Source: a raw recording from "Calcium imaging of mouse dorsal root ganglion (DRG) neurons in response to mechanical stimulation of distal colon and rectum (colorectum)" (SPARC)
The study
The authors record calcium signals in mouse dorsal root ganglia (DRG, T12 to S1) kept ex vivo and still connected to the colorectum, to map sensory neurons that respond to mechanical (distension, mucosal shear) and chemical stimuli there.

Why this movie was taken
It is one of many recordings across ganglia, animals and stimuli, not chosen for what it shows. It is the L2 ganglion of a male mouse (23.8 weeks, saline group). VGLUT2 neurons express GCaMP6f (brighter when calcium rises); widefield. The stimulus, read from the file name, is fluid flow along the colorectal lining; onset times are not recorded. Only a small share of a ganglion's neurons serve the colon. Top: fluorescence, reduced in size. Bottom: same field, aligned, each spot's rise over baseline relative to its surroundings (black none, white 4%), lightly smoothed; it hides field-wide changes, and movement, focus shifts, debris or dust can light it up. 175 frames, 0 to 34.8 s, one in 12 kept, so brief events can be missed. Scale unknown; the record's pixel size and frame rate do not fit this file.

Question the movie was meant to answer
Do any cells in this ganglion change calcium during the recording, and if so which, when and how?

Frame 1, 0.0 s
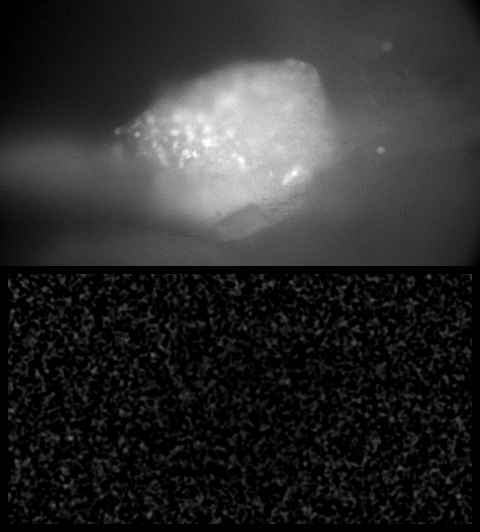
The L2 ganglion houses the cell bodies of sensory neurons, each with a single axon that splits into one branch to the periphery and one to the spinal cord. A colonic neuron's endings lie in the gut wall. When flow shears the lining, mechanically gated channels there should depolarize the ending, either directly or through signals from epithelial cells. Spikes then travel up the axon and, on invading the soma, open voltage-gated calcium channels; GCaMP6f binds that calcium and brightens within a fraction of a second. In a similar preparation single spikes stayed separable up to 4 Hz (PMC6513768), so one spike fades within a few tenths of a second and a train more slowly. The soma thus serves as a remote readout of events in the gut. Because L2 also serves skin, muscle and other viscera, and lies at or just below the T10 to L1 ganglia usually credited with the splanchnic colonic afferents (PMC6288476), most of its neurons should stay silent even if the stimulus works.

At present the ganglion looks quiet. Somata stand out individually in its tapered end, with another bright group near the opposite lower margin, while deeper or unfocused cells merge into a haze. That brightness reflects indicator level, resting calcium and focus, so a bright cell is not necessarily a firing one. The relative-change map holds only fine speckle, somewhat fainter over the ganglion than outside it, with no soma-sized rise. Whether flow has begun is unknown.

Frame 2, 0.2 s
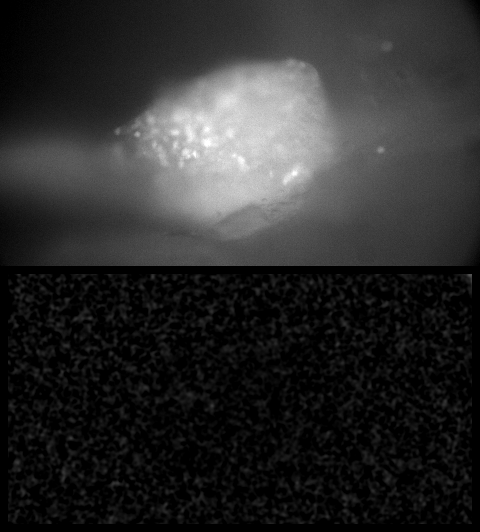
No neuron in the ganglion shows a detectable calcium rise over this first fifth of a second. The somata of the tapered end and the bright group near the opposite margin keep the same brightness and arrangement, and the relative-change map still holds only speckle, fainter than before and no stronger over the ganglion than outside it. A burst of spikes reaching a soma in this time should already have begun to brighten it, since GCaMP6f rises within tens to hundreds of milliseconds, so these cells were probably not firing strongly. One or two spikes, or activity in deep cells blurred into the haze, could still go unseen. The silence fits either a colon not yet exposed to flow or an L2 population with few colonic afferents in view; without an onset time, the frames cannot separate these.

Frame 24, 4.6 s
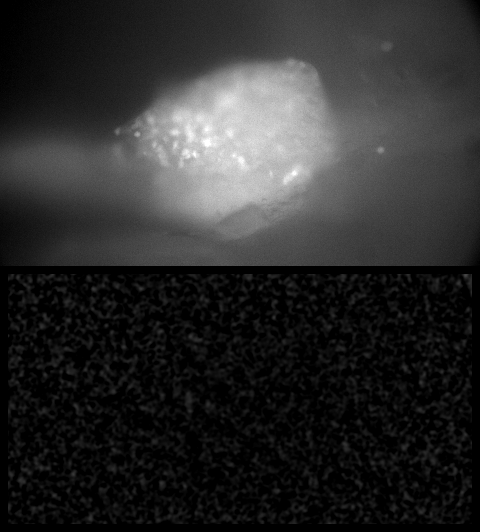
The ganglion's neurons stay quiet through the next four and a half seconds, with no soma showing a calcium rise that lasts or stands out from the noise. The distinct somata of the tapered end and the group at the opposite margin keep their brightness, and the tissue lies still. The relative-change map holds only speckle that reshuffles from moment to moment, slightly weaker over the ganglion than outside it, whereas a burst should leave a soma-sized glow fading over about a second.

This longer silence says more than the first fifth of a second did: the resolvable cells are probably not firing in repeated bursts. That suits sensory neurons; colonic mucosal afferents in particular are generally silent until the lining is touched (PMC6288476). A neuron firing steadily throughout could still escape notice, because its raised calcium would be part of its baseline. Nothing yet marks the arrival of flow in the colon, so this is best read as a resting baseline and not as evidence of insensitivity to shear.

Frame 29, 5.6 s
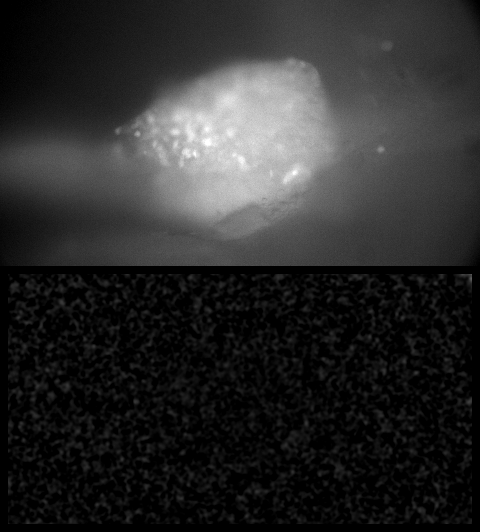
The ganglion is abruptly disturbed at 5.4 s, and its neurons do not answer with calcium in the first moments. The tissue jumps by a small fraction of a soma's width and the field dims at once, by about 1% over the ganglion and 2 to 4% over much of the surrounding bath. Calcium falling in neurons would dim the ganglion most, so this is mechanical or optical. In another ganglion of this study, an L6 recorded during shear, a similar sudden dimming is followed within seconds by neurons firing. The jump here therefore probably marks the start of the stimulus reaching the preparation, although no onset is recorded.

The well-resolved somata in the tapered end keep their pattern. A weak patch among them at the start, about half a percent, is gone before the jump and does not count as firing. The faint smudge that appears in the relative-change map at the bright lower group arrives with the jump, while those cells dim slightly with the rest of the field. It lies beside very bright cells where a shift leaves a false edge, so calcium entry there is unlikely.

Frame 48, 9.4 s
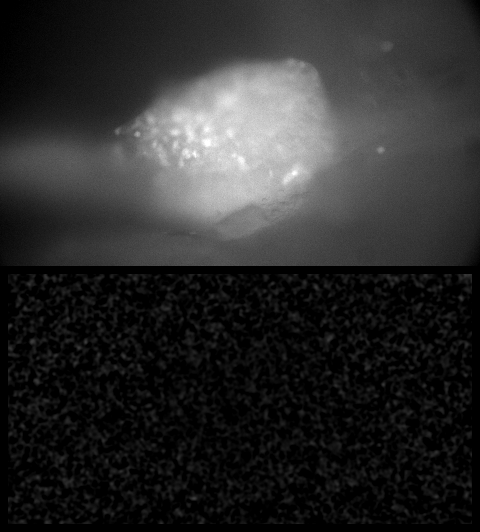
The ganglion's neurons stay quiet for nearly four more seconds while the whole preparation is held in its displaced, dimmer state. The displacement lasts until 9.2 s and then largely reverses within one or two moments. The faint rise of about half a percent at the upper border of the lower bright group lasts just as long and disappears with it. A neuron's calcium would not be expected to switch on and off exactly with the position of the tissue, so that patch is best explained as an edge effect of the shift.

The tapered-end somata keep their individual brightness, and the map's speckle is no stronger over the ganglion than outside it. If the displacement reflects flow reaching the colon, as is probable, then its first seconds excite none of the cells resolved here. Colonic mucosal afferents give brief bursts when the lining is touched (PMC6288476), so this is when a response might have been expected. Any that were excited are few, weakly driven or too deep to resolve.

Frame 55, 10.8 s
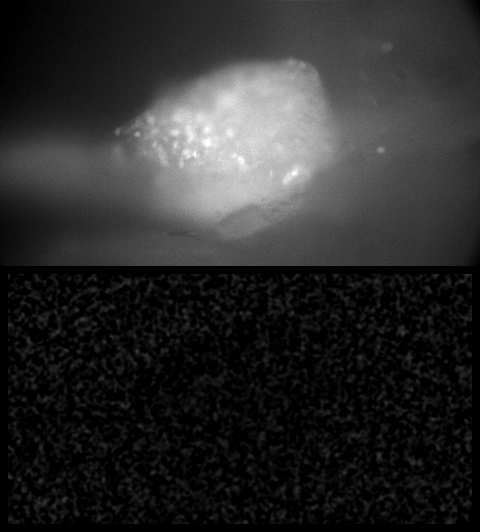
The L2 neurons remain silent for another 1.4 s, while the preparation changes from a steady displacement to an unsteady one. The tissue has returned close to its starting place, but its position and the brightness of the field now fluctuate from moment to moment. The bath flickers more than the ganglion, so the flicker is not neuronal calcium. It would suit liquid moving through or around the preparation, though the movie does not show its source.

No soma in the tapered end brightens against its neighbours, and the relative-change map shows no soma-sized patch that persists. The bright group at the lower margin keeps its outline and flickers only with the field. Because the speckle is fainter over the ganglion than outside it, a modest response in a well-focused soma should be comparatively easy to see, so the lack of sustained firing in those cells is fairly secure, while deep cells remain untested.

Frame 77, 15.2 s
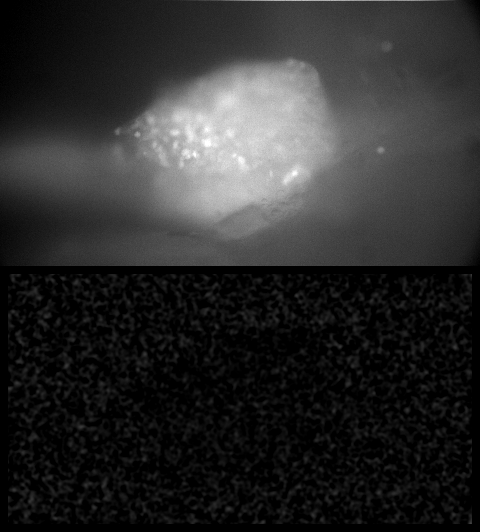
The L2 neurons stay silent for another 4.4 s, and what changes is mechanical rather than neuronal. No soma in the tapered end or the lower bright group gains a rise that persists; both keep their relative brightness while the field goes on flickering by one or two percent.

A faint band builds in the relative-change map just outside the ganglion's upper edge from about 12 s, with a darker strip just inside it. It is strongest at 13.8 s and weaker but still present at 15.2 s. Firing neurons would light up as separate soma-sized spots within the ganglion. A rim tracing the outline instead suggests that the ganglion shifted or defocused slightly, or that the haze around it brightened against it.

If flow is now running in the colon it could be shaking the preparation through the nerve or the bath, which is a guess. The resolvable neurons give no sign of being driven, while weak firing or activity in deep cells remains possible.

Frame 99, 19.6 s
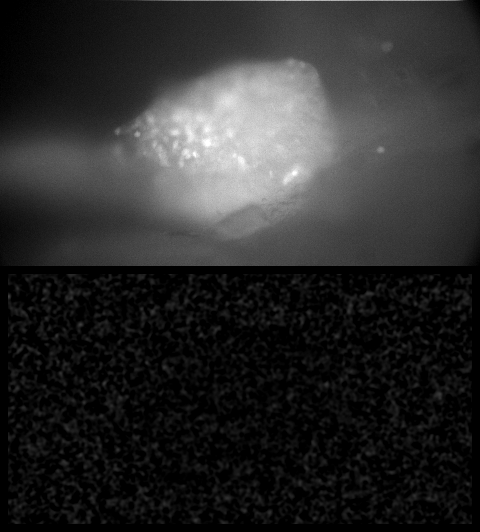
The L2 neurons pass another 4.4 s without a detectable calcium response. No soma in the tapered end gains brightness on its neighbours, the lower bright group keeps its outline, and the relative-change map shows no soma-sized patch that persists. The irregular flicker of the field and the jitter of the tissue continue, and the resolved cells follow them only as the rest of the ganglion does.

The darker strip inside the ganglion's upper edge lingers until about 16.6 s and then mostly evens out, so that disturbance left no firing in its wake.

Many mechanosensitive afferents in other work fire mainly at stimulus onset and then adapt. A burst that raised a well-focused soma by about 5% and faded over half a second or more should have been caught; a single spike between the frames shown could have been missed. The tissue jump at 5.4 s, the jitter since 9.4 s and the absence of any neuron following them favour a preparation that is being perturbed, probably by flow, without strong drive to the neurons resolved here.

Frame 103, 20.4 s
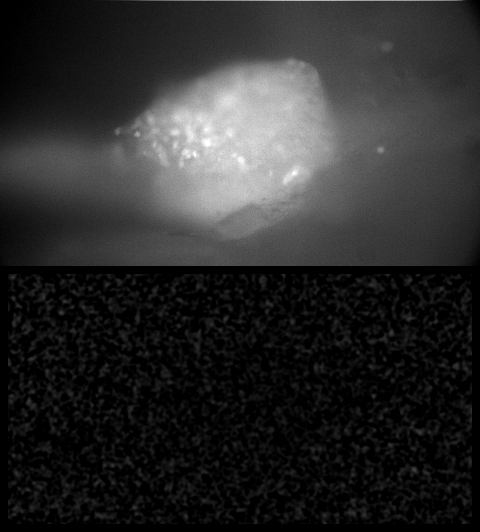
The L2 neurons show no calcium response over this further 0.8 s, and the small changes present look mechanical. A faint band with a darker strip beneath it returns along the ganglion's upper edge in the relative-change map at about 19.8 to 20.0 s, and is nearly gone by 20.2 s. It is barely above the speckle, but its resemblance to the disturbance near 13.8 s fits the same tissue jitter, here briefer and weaker.

At 20.4 s the whole field dips, by about 2% outside the ganglion and less over it, and the lower bright group dims with it. None of the resolved cells gains a soma-sized rise, so their slight change in appearance is the field's dimming and not calcium. The interval is too short to add much to the case for silence.

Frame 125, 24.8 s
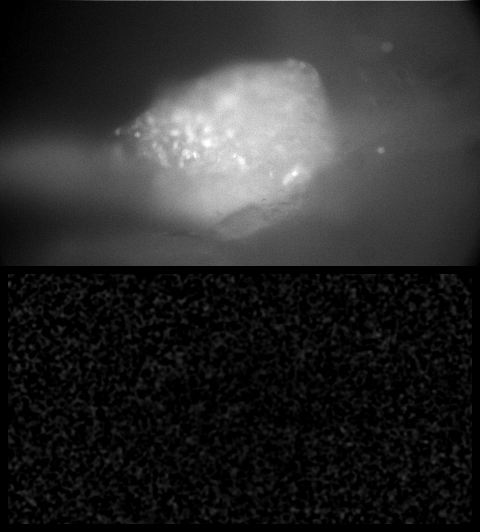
The L2 neurons give no convincing calcium response over another 4.4 s, although the preparation is now flickering at its strongest. The bath around the ganglion dips by about 2.5% for single moments at 22.4 and 24.4 s, while the ganglion dips far less, so neither dip is neuronal. At about those times the relative-change map along the upper edge reverses, with the rim just inside the ganglion a little brighter than the tissue outside it, as expected when the surrounding light drops or the tissue shifts.

The weak marks in the relative-change map near the outermost cells of the tapered end around 24.0 s are no stronger than the speckle seen there at most other times, so they are not evidence of spiking. The resolved somata keep their relative brightness, and the lower bright group keeps its outline. Sustained new firing in well-focused somata remains unlikely even if flow is reaching the colon.

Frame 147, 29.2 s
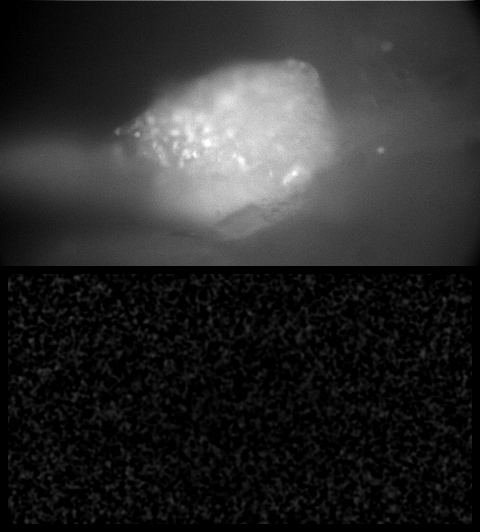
The L2 neurons remain at rest as the disturbance of the preparation ends. The last dip of the field comes at 27.0 s, and after 27.2 s the flicker falls several-fold and the tissue lies almost as still as before 5.4 s. In the L6 ganglion recorded during shear, the field recovers at nearly the same time, and neurons fire close to that moment. The calming here therefore probably marks the end of flow, though no offset is recorded.

No soma in the tapered end brightens against its neighbours at this transition or in the two seconds after it, and the lower bright group is unchanged. Neither the probable start nor the probable end of the stimulus has drawn a response from a resolved cell.

The time labels seem roughly right: in distension recordings of this ganglion the field dims in steps a little under 5 s long, close to the 5 s pressure steps used in earlier work (PMC6513768). Lasting or frequently repeated new firing in well-focused cells remains unlikely; brief spikes and deep cells remain untested.

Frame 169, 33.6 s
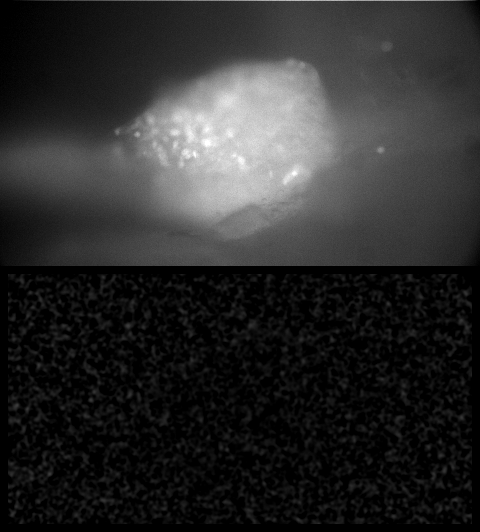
The L2 neurons stay at rest over another 4.4 s, with no calcium rise that can be called a response, in tissue that is now still. The nearest candidate is a faint patch over the upper somata of the tapered end at about 32.0 to 32.4 s, a rise of roughly 0.5 to 0.8%. It is not distinct at 31.4 s and weakens by 32.8 s. A spike or two in one soma could do this, but so could noise or a slow focus drift of bright cells against the dark edge, and random fluctuations of similar size occur elsewhere in the ganglion. A second small rise just inside the upper edge, at about 33 s, is matched by a dip just outside it, as a slight edge shift would produce.

The lower bright group is unchanged. With little more than a second left, the resolved somata have shown no sustained firing that began during the recording. Most probably serve other tissues. If the tissue movement between 5.4 and 27.2 s marks the flow, they were silent through it, but that timing is inferred and one silent pass cannot show insensitivity to shear.

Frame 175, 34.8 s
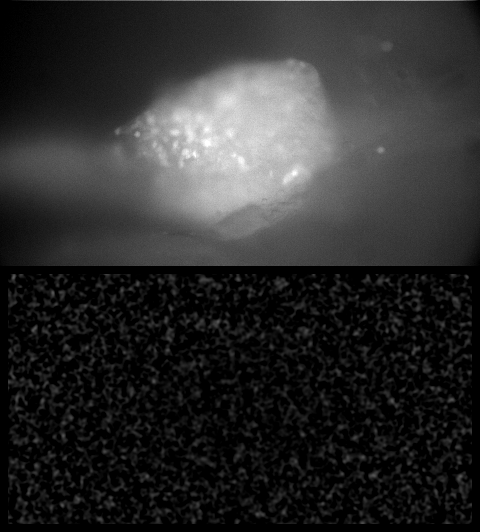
The L2 neurons end the recording without a calcium rise that can be called a response. A weak patch over the upper somata of the tapered end at about 34.2 to 34.4 s, again roughly half a percent, lies close to the one at 32.2 s. Sparse spiking in one cell or a slow focus drift at the dark edge could each do this, and the rise is too small to decide. Another faint patch, at about 34.0 to 34.6 s, lies just outside the ganglion's upper edge, so it is not a firing soma. The stronger speckle at 34.8 s covers the whole field, as at 0.0 s, so it probably reflects less smoothing at the ends of the recording.

The clearest change confined to a cell is a fall: one dim soma at the inner side of the tapered-end cluster lost about half a percent relative to its surroundings, mostly in the first 10 to 15 s. The same spot brightens at the end of a distension recording of this same field. The fall may therefore be leftover calcium clearing, though it is close to the limit of detection. Over the whole recording no resolved neuron shows a convincing new response. Most probably serve other tissues or were not driven strongly enough; brief spikes, steady firing and deep cells stay hard to detect.

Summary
L2 sensory neurons extend one axon branch to the periphery and another to the spinal cord. In those serving the colon, shear should depolarize endings in the gut wall. Spikes invading the soma then admit calcium, which brightens GCaMP6f. Here, no resolved soma showed a convincing new calcium rise from 0 to 34.8 s. The somata in the tapered end and the bright group at the opposite lower margin kept their relative brightness and outline, so neither sustained firing nor repeated bursts probably began in them.

What changed was mechanical, and it had a clear time course. The tissue lay still until 5.2 s, jumped slightly at 5.4 s while the field dimmed, stayed displaced until 9.2 s, then jittered and flickered until about 27.2 s and was quiet afterwards. The bath changed more than the ganglion, so this was not calcium. Distension recordings of the same ganglion dim in steps like the pressure protocol, and an L6 shear recording dims from 5.8 to 27.6 s, when its neurons fire. Flow therefore probably ran from about 5.4 to 27.2 s here, which is an inference. A band along the upper edge near 13.8 s, and briefly at 19.8 to 20.0 s, belongs to this jitter.

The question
No cell changes calcium in a way I would call a response, so I cannot name a responding cell or a time. For well-focused somata, lasting or frequently repeated new firing is unlikely, including at the probable start and end of flow: a rise of about 5% fading over half a second or more would nearly always stand out. In the L6 shear recording several neurons rise by 3 to 6% and are unmistakable. Faint patches over the upper tapered-end somata at 32.2 and 34.2 to 34.4 s, under 1%, remain unresolved.

It cannot exclude single spikes, brief events between the kept frames, firing present throughout, or activity in blurred deep cells. The raw fluorescence shows no ganglion-wide rise beyond about 1% that the bath does not share. If the inferred timing holds, the resolved cells were not strongly driven by this flow. That suits L2, since colonic splanchnic somata are usually placed in T10 to L1 (PMC6288476), but one recording cannot establish insensitivity to shear.

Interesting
1. One dim soma at the inner side of the tapered-end cluster lost about half a percent relative to its surroundings, mostly over the first 10 to 15 s. The same spot rises by nearly 2% at the end of a distension recording of this field. It could be a colonic afferent clearing calcium from earlier activity. Confidence is low to moderate, because the fall is near the detection limit and the interval between recordings is unknown. Its trace in every frame, with acquisition times and repeated distension, would test this.

2. The faint late patches at 32.2 and 34.2 s lie close together, after the tissue had calmed. Sparse spiking in one cell is possible, but slow focus drift beside a dark edge is as likely. Full-rate traces would separate a fast rise from a drift.

3. Tissue movement seems to report the stimulus: a jump, a held displacement, then jitter that stops. I am confident of the movement and moderately confident that flow caused it. Logging valve times, or imaging with flow diverted from the colon, would settle it and provide the missing onset.

